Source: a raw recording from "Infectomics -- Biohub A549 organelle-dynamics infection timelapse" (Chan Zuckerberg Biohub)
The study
The archive images live human lung adenocarcinoma A549 cells carrying fluorescent organelle reporters, uninfected or infected with Zika or dengue virus, by label-free and light-sheet fluorescence microscopy. With this marker, uninfected and dengue (MOI 5) fields are listed.

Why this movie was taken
It is one of 12 dengue fields (wells A2, B4) in a collection following organelles during infection; it was not chosen for what it shows. This is well B4, dengue at MOI 5. Top: fluorescence, green = TOMM20 (mitochondria), magenta = mCherry viral infection sensor. From general knowledge, not the record, such sensors are anchored in the endoplasmic reticulum and enter the nucleus once cut by the viral protease. Bottom: label-free phase of the same field, one plane. 32 frames, 24.9 min apart, 5 to 17.88 h after infection (taking the archive's time as the first frame); 0.168 µm per pixel. Fluorescence is a projection that may not span the whole cell depth, shown with gamma 0.7 and fixed contrast; the brightest parts can saturate. Bleaching, drift and focus are uncorrected; one empty end frame was cut. Fields of one well may overlap.

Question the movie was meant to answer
Do the sensor's location and brightness, the mitochondria and the cells' appearance change over these hours, and if so when and in which cells?

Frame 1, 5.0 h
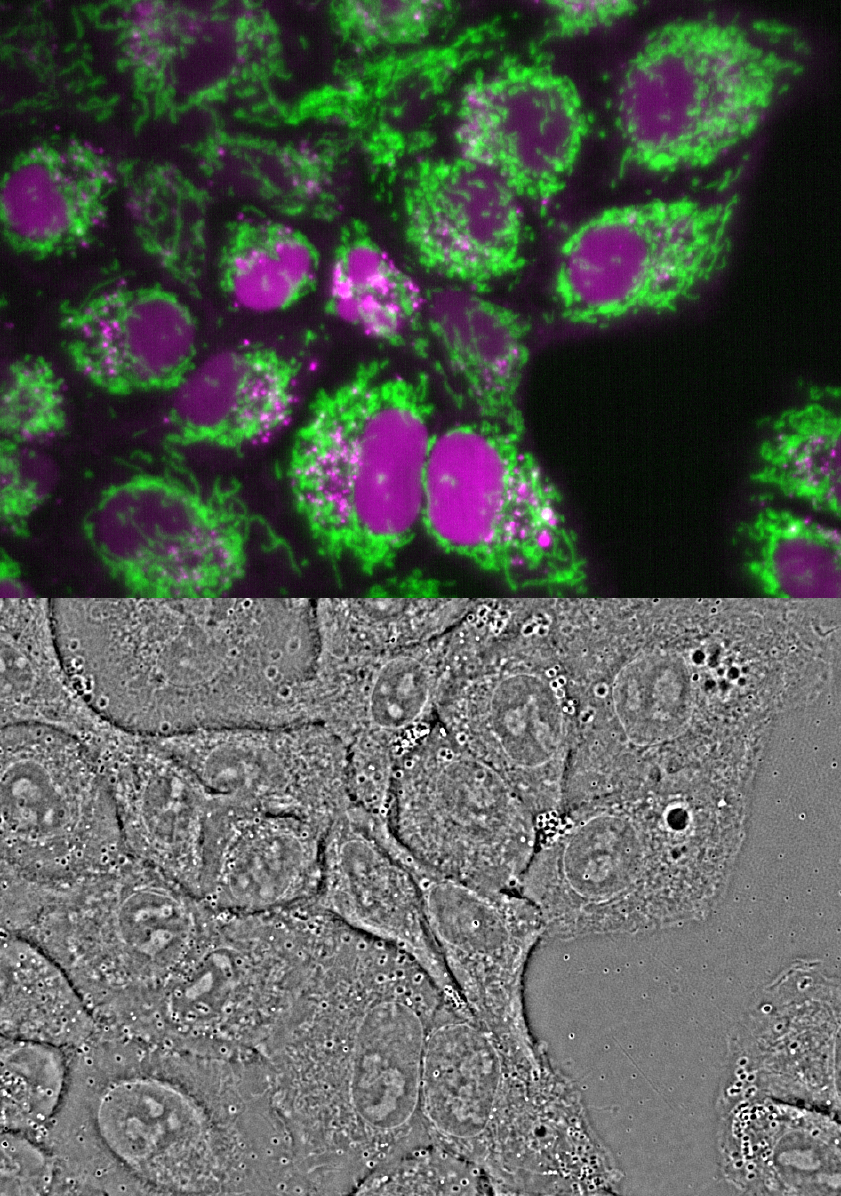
These A549 cells are a spread epithelial sheet bordering bare substrate, and the experiment asks what dengue does to them as it replicates. Dengue genomes are translated at the endoplasmic reticulum into a polyprotein that the viral NS2B-NS3 protease helps cut. If the sensor works as such sensors generally do, that protease frees mCherry from the ER to enter the nucleus. TOMM20, in the mitochondrial outer membrane, reports the network's shape; in other work dengue alters mitochondrial fusion and antiviral signalling.

At 5 h the cells look healthy: they are flat and attached, with smooth nuclear outlines, clear nucleoli and no blebbing. Mitochondria form dense threads and short rods around nuclei; differences in TOMM20 brightness probably reflect reporter expression. The sensor, however, is already nuclear in many cells, strongly in the large adjacent pair and weakly in others, over a cytoplasmic haze. Uninfected fields keep it around the nucleus instead, which favours viral cleavage over leak, although they come from one separate well. The timing is early: a similar reporter in U2OS cells began to move about 8 h after dengue infection (PMC9640912), so the infection clock may be offset. Juxtanuclear mCherry puncta, heaviest over the lobed nucleus of one small central cell, are probably lysosomes, where mCherry resists degradation.

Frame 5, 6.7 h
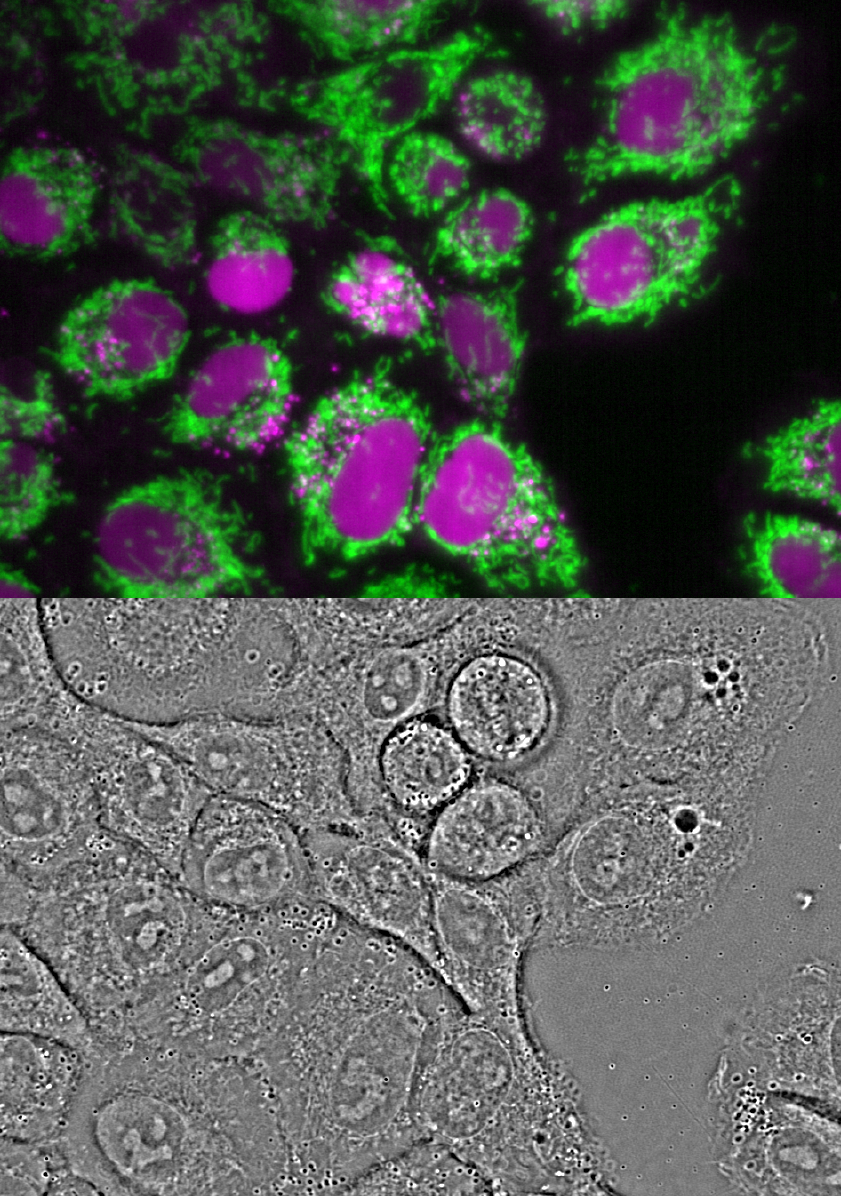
Sensor moves from cytoplasm to nucleus while two neighbouring cells enter mitosis, so the sheet is still cycling. In non-dividing cells, nuclear mCherry rises by about a quarter since 5 h while the cytoplasmic haze falls by about 40%; in both free-edge cells the nuclear rise is more than half. TOMM20 barely changes, and uninfected cells keep their haze over the same hours, so transfer by cleavage fits better than focus, bleaching or simple accumulation. Viral protease is the likely cause.

The lower dividing cell is round by 5.4 h, has split into two daughters by 5.8 h, and shows sensor-positive nuclei again in both by 6.2 h. Its upper neighbour then rounds up, and by 6.7 h has lost its nuclear outline and its compact nuclear mCherry, as expected when envelope breakdown releases nuclear protein. Division alone can therefore empty and refill the nucleus of sensor that is already cut. TOMM20 shows short, separate mitochondria in the first rounded cell, probably mitotic fission (driven by Drp1 in other cells) that helps share them between daughters, rather than viral damage. Other mitochondria remain threads and rods, and no cell appears to be dying.

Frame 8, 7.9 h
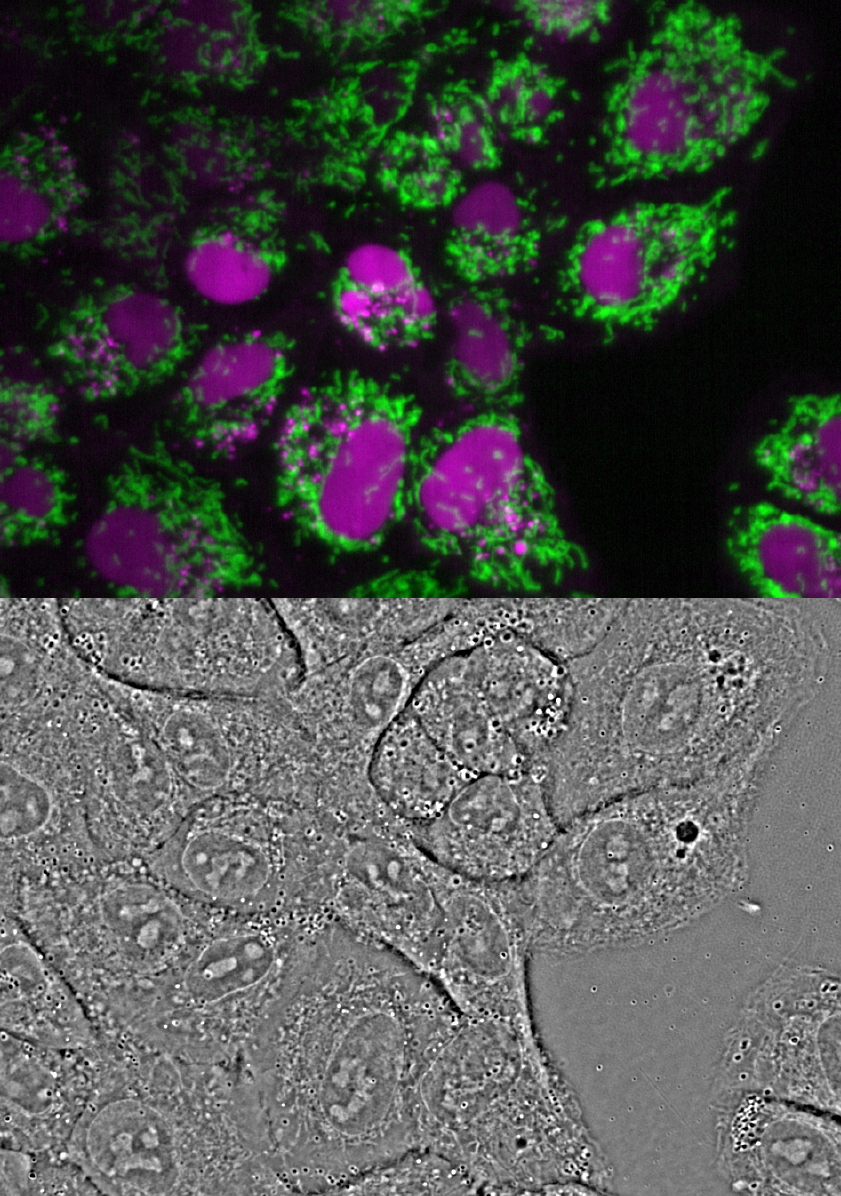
Mitosis is finishing normally and continuing to recruit cells, so dengue exposure has not stopped the cycle here. The upper rounded cell has split by 7.1 h, and by 7.9 h its daughters are flattening against their neighbours, with weak nuclear mCherry returning as their nuclei re-form. A third cell, at the sheet's upper margin, rounds up by 7.1 h on retraction fibres, then respreads, apparently as two daughters.

In the small central cell, the lobed nucleus comes into view as mitochondria and puncta shift off it. At 7.1 h its lobes are also clearly brighter than at 5 h, so uncovering is only part of the change and sensor probably entered this nucleus too.

At 7.9 h nuclear mCherry dips in many cells, but TOMM20 falls even more, so focus or depth probably explains the dip. The cytoplasmic sensor haze is now about half its 5 h level, and nuclei stand out about twice as strongly from it, which keeps continued cleavage likely. Mitochondria look shorter and more separate in many cells; with TOMM20 also dim, a focus change could exaggerate fragmentation. No cell is visibly dying.

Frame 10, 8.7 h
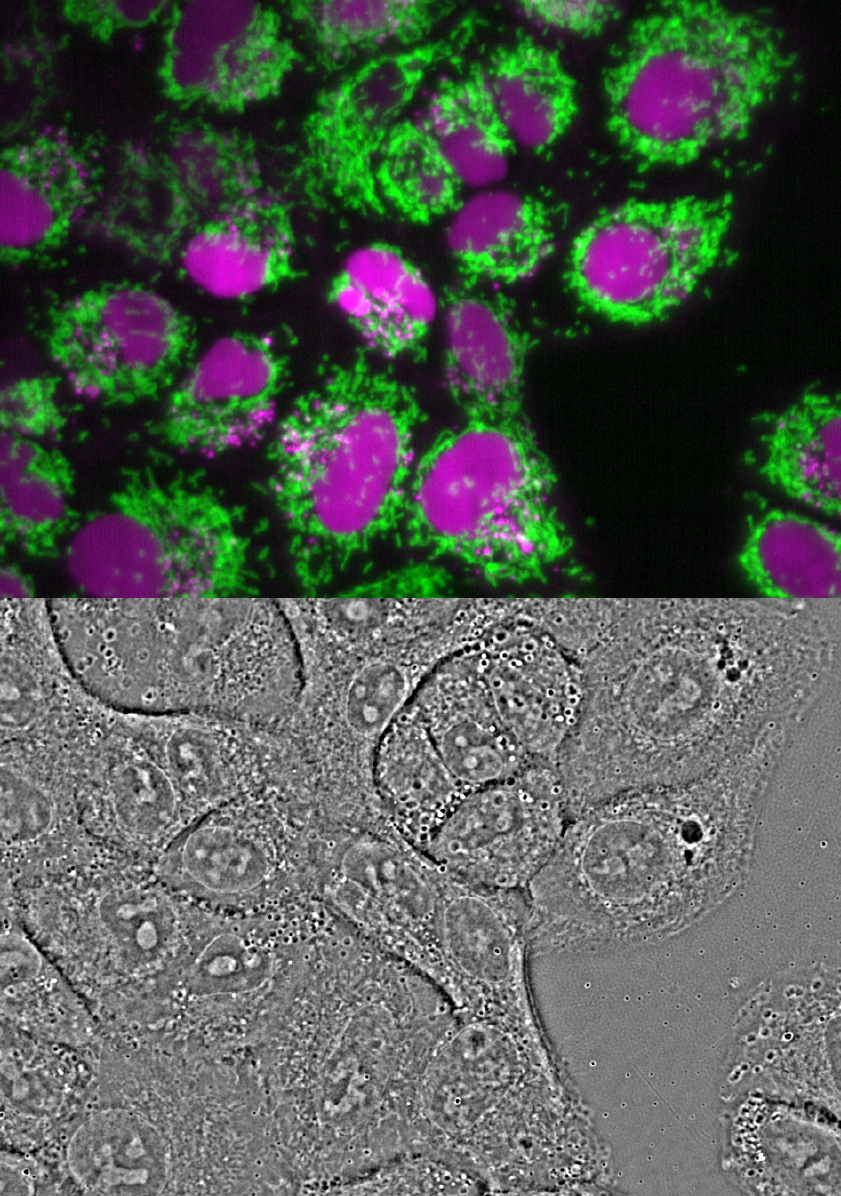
The cells that divided are settling back into interphase: in the compact cluster beside the free edge, at least two now carry distinct nuclear mCherry and clear nucleoli. Rebuilt nuclei probably re-import sensor fragments that were already soluble, so this refilling does not by itself show new viral cleavage.

Elsewhere nuclear mCherry recovers from its 7.9 h dip together with TOMM20, so that step is mostly optical. Compared with 5 h, however, non-dividing nuclei are about 30% brighter although TOMM20 is slightly dimmer, and the cytoplasmic haze stays near half. That combination fits sensor lost from the ER and gained by nuclei, as viral protease would cause. Mitochondria again look dense, with threads and rods, some lying across nuclei, so the shortening I noted at 7.9 h was not a progressive fragmentation.

The small central cell remains the brightest for mCherry, and its nucleus is plainly lobed, with a smooth round body a few micrometres wide beside it. That body is probably a nuclear lobe or micronucleus, distinct from the lysosome-like puncta nearby. Cells stay spread and attached, with no visible death.

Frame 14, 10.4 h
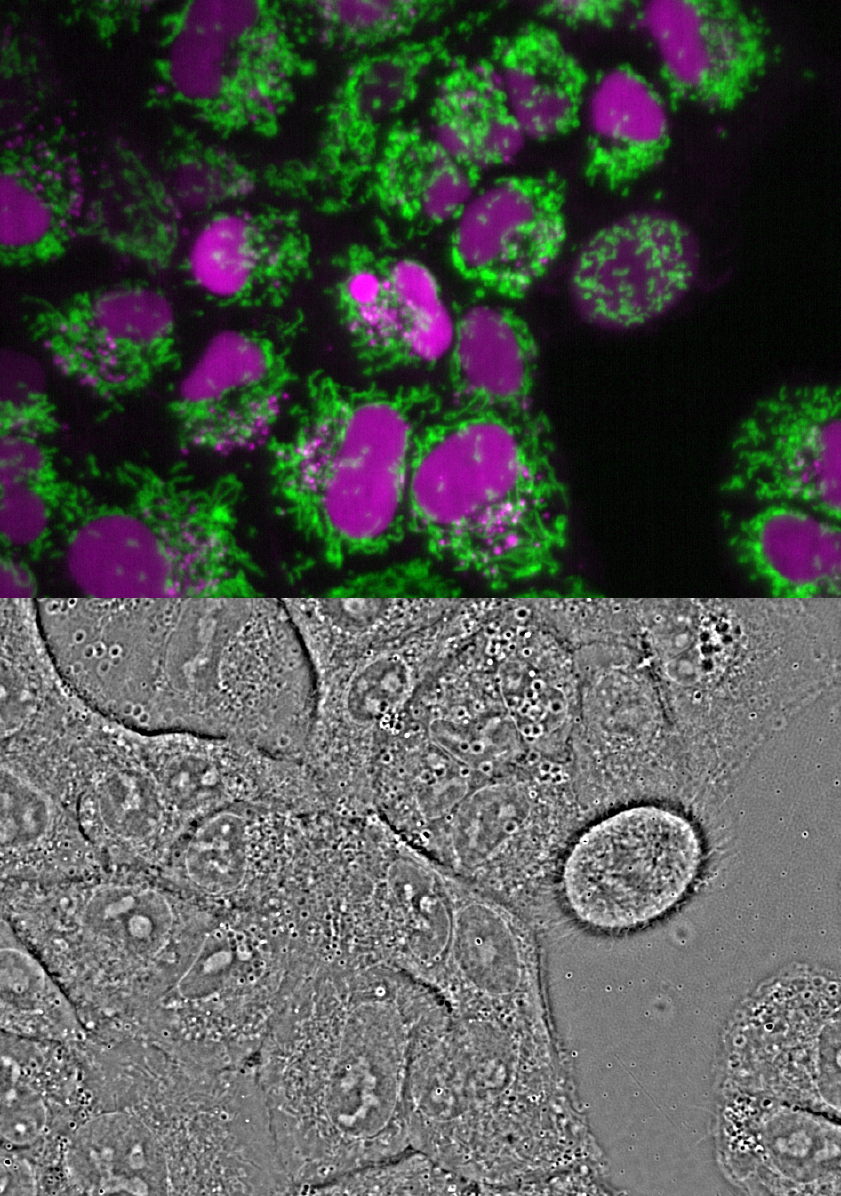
Both free-edge cells enter mitosis in turn, so at 10.4 h dengue exposure still has not blocked division. The upper one is round by 9.2 h and has split by 9.6 h; its two daughters then flatten and regain compact nuclear mCherry by 10.0 h. The lower one draws in its lamella at 10.0 h while its nuclear mCherry dims and haze appears in the cytoplasm, probably because the nuclear envelope has begun to leak. By 10.4 h it is round on retraction fibres, with short mitochondria scattered around a mitochondria-poor centre where the chromosomes probably lie.

In the small central cell, the round body separates from the nucleus, which becomes crescent-shaped, favouring a micronucleus over a lobe, although a thin bridge could be missed. Its intense mCherry suggests that its envelope still retains protein.

Non-dividing cells show no sustained nuclear mCherry rise, their mitochondria remain threads and rods, and none is visibly dying.

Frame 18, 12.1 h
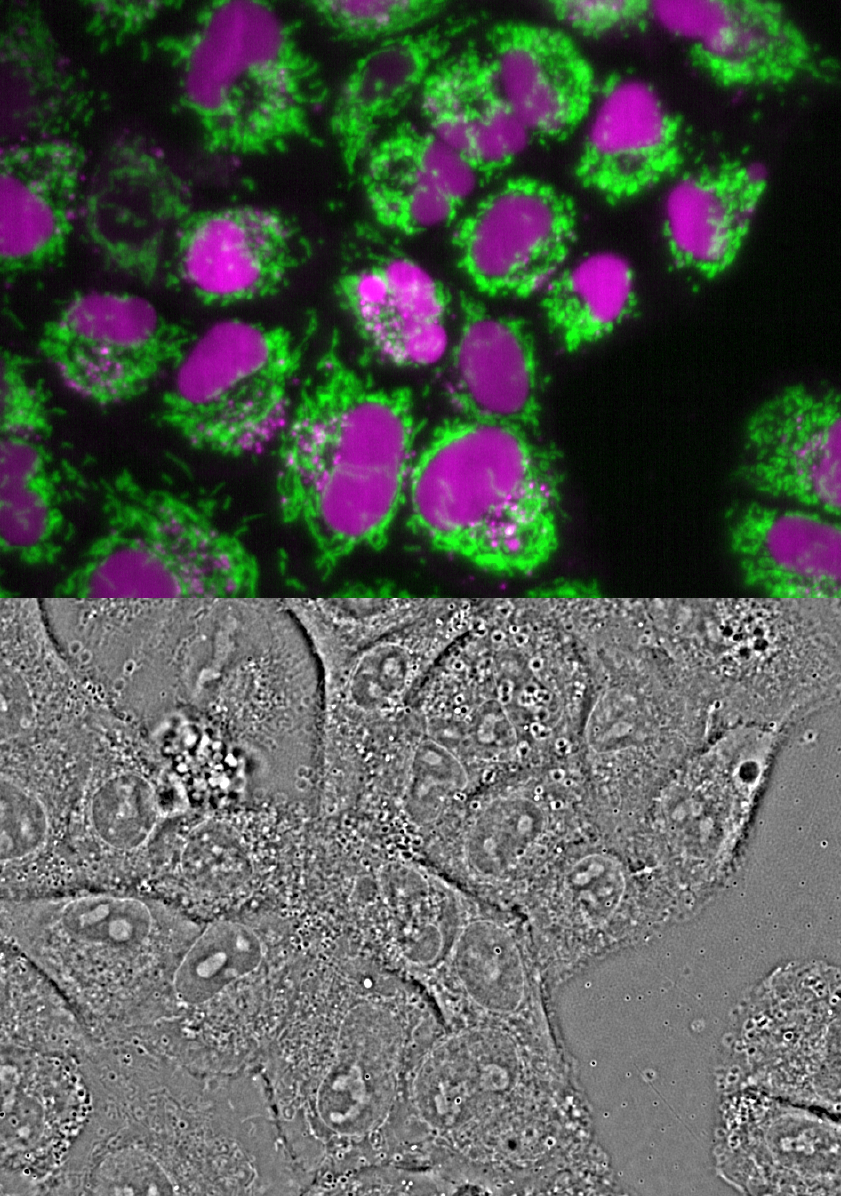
The last free-edge cell completes mitosis while, elsewhere in the sheet, the first cell visibly dies. The rounded cell has split by 10.8 h. Its daughters hold small nuclei in a faint mCherry haze, and by 12.1 h they have spread and their nuclei have enlarged and brightened as the haze fades. That fits re-import of sensor already soluble in the mother, with little need for new cleavage.

Beside the dim cells at the upper left of the sheet, a flat, nucleated cell still present at 10.8 h is replaced by 11.2 h with a cluster of blebs that persists, while its weak nuclear mCherry and faint TOMM20 disappear from that spot. Collapse within 25 minutes suggests apoptosis. Its sensor was dim overall but several times stronger in the nucleus than in the cytoplasm, unlike in uninfected cells, so infection is a plausible cause; one death cannot prove it.

In the small central cell, the putative micronucleus again abuts a lobed nucleus partly covered by mitochondria, so a connected lobe remains possible. Other nuclei brighten by about a third, but TOMM20 also rises by a quarter, so much of this is probably optical. One large cell at the upper margin gains more, its nuclear mCherry rising to between 1.6 and 2 times its earlier level. Mitochondria stay threadlike in the large pair.

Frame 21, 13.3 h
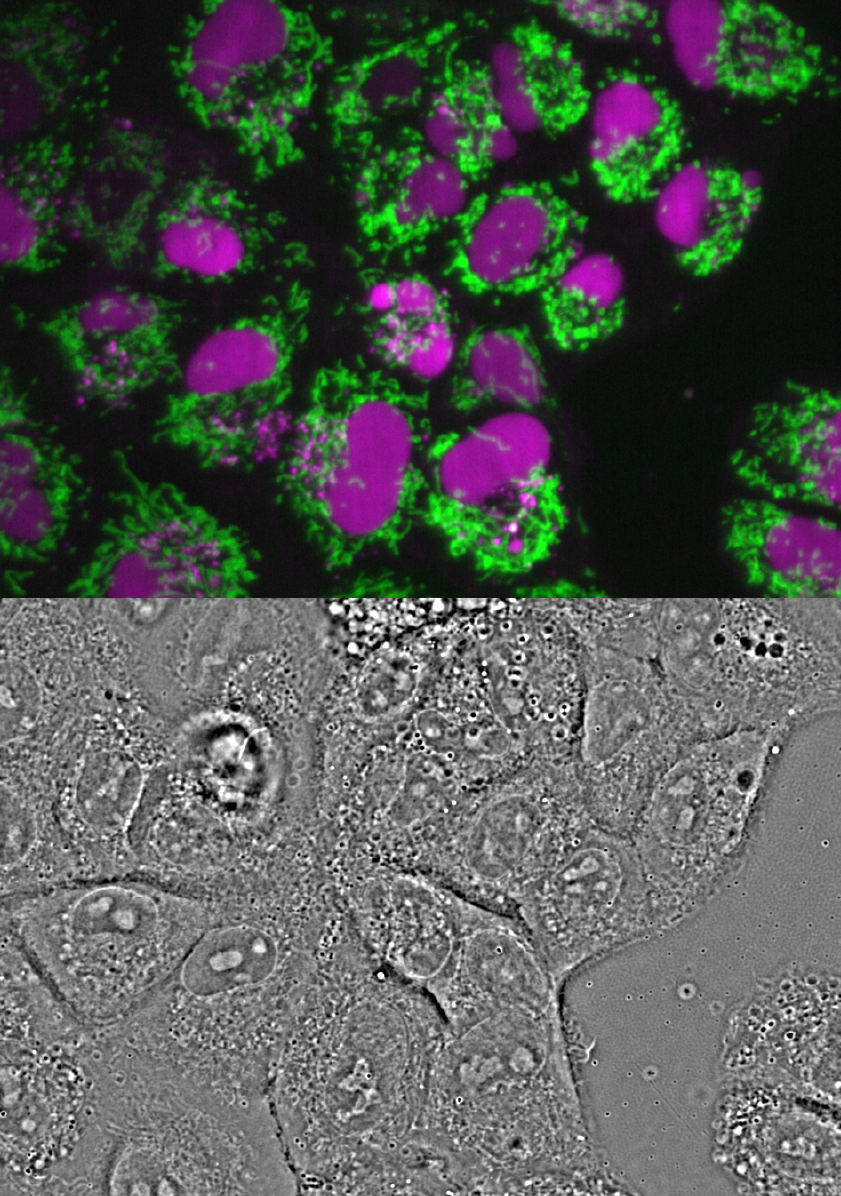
Cell death now spreads beyond a single cell, while the rest of the sheet stays attached. The first dead cell keeps its blebs until 12.5 h, then becomes one smooth, rounded body by 12.9 h and blurs out of the plane by 13.3 h. That probably reflects secondary necrosis, in which an uncleared apoptotic cell swells as its membrane fails. At the upper margin, another bleb cluster appears at 12.9 h and broadens by 13.3 h. The cell there had a sensor-positive nucleus, about as bright as most of its neighbours', until 12.5 h; at 12.9 h a compact mass of mitochondria and mCherry puncta takes its place, and that mass has faded by 13.3 h. This is probably a second apoptosis, although the cell is partly out of view. Its nuclear sensor makes infection a plausible cause, not a proven one.

Survivors show no nuclear mCherry rise. Their mitochondria look shorter and more separate at 13.3 h, but haze falls too, as at 7.9 h, so better focus may explain this. In one of the large pair, the nucleus indents around mCherry puncta, a location typical of lysosomes near the centrosome. The small central cell keeps its separate-looking round body and lobed nucleus.

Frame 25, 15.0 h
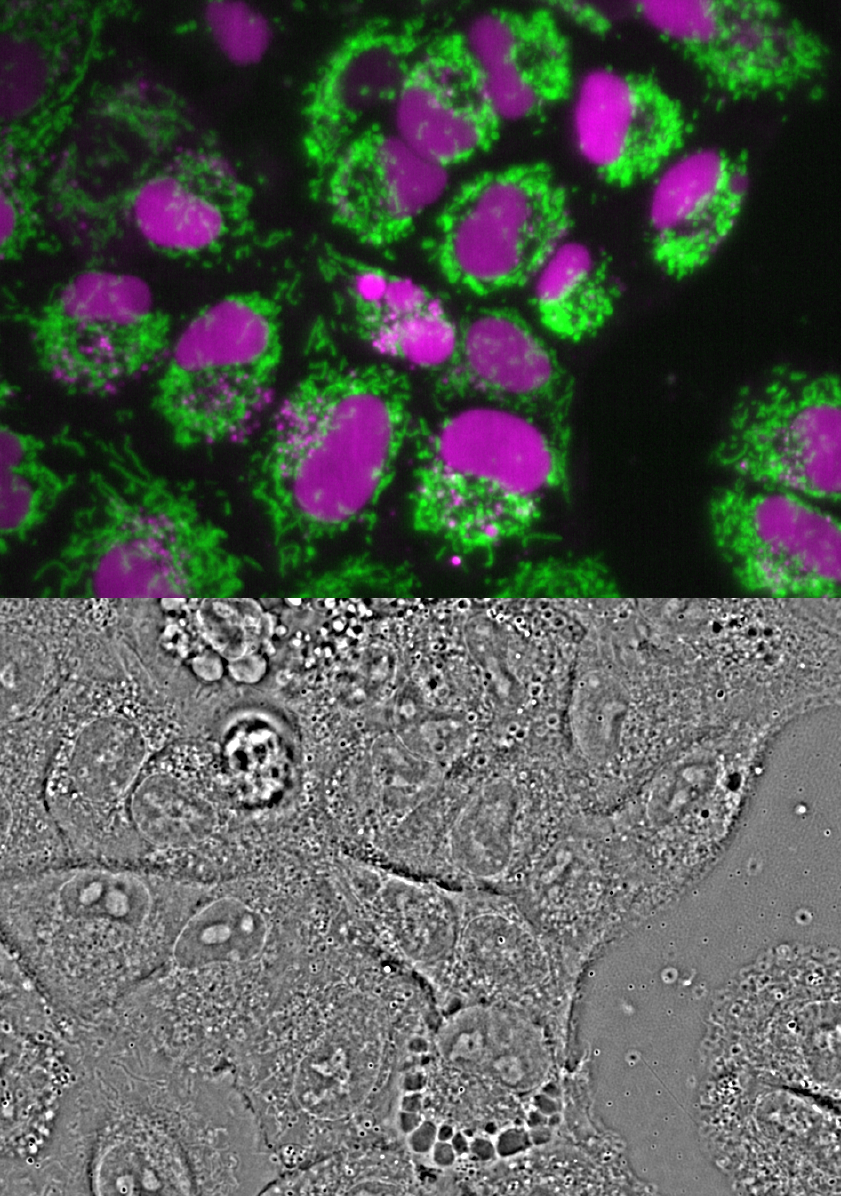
One of the large pair with strong nuclear sensor now builds a belt of vacuoles. Small ones line its lower edge at 13.7 h, form a chain by 14.1 h, and are fewer and larger in places by 15.0 h, suggesting swelling and fusion. Their low phase signal suggests watery contents; their peripheral position favours macropinosomes or swollen endosomes, though dilated ER is possible. The nucleus keeps its mCherry and loses its indentation while mitochondria gather inside the belt, so the cell is stressed or remodelling, not visibly dead.

At the upper margin, a third cell dies between 14.6 and 15.0 h: the large cell whose nuclear sensor had risen by 12.1 h and then held steady. It erupts into large blebs, its nucleus shrinks and TOMM20 vanishes, probably apoptosis. A rise within the cell hours before collapse makes infection a stronger candidate, although this movie carries no marker linking viral activity to the death.

Survivors show no shared sensor rise, and many still have mitochondrial threads, so the shortening at 13.3 h was not progressive fragmentation.

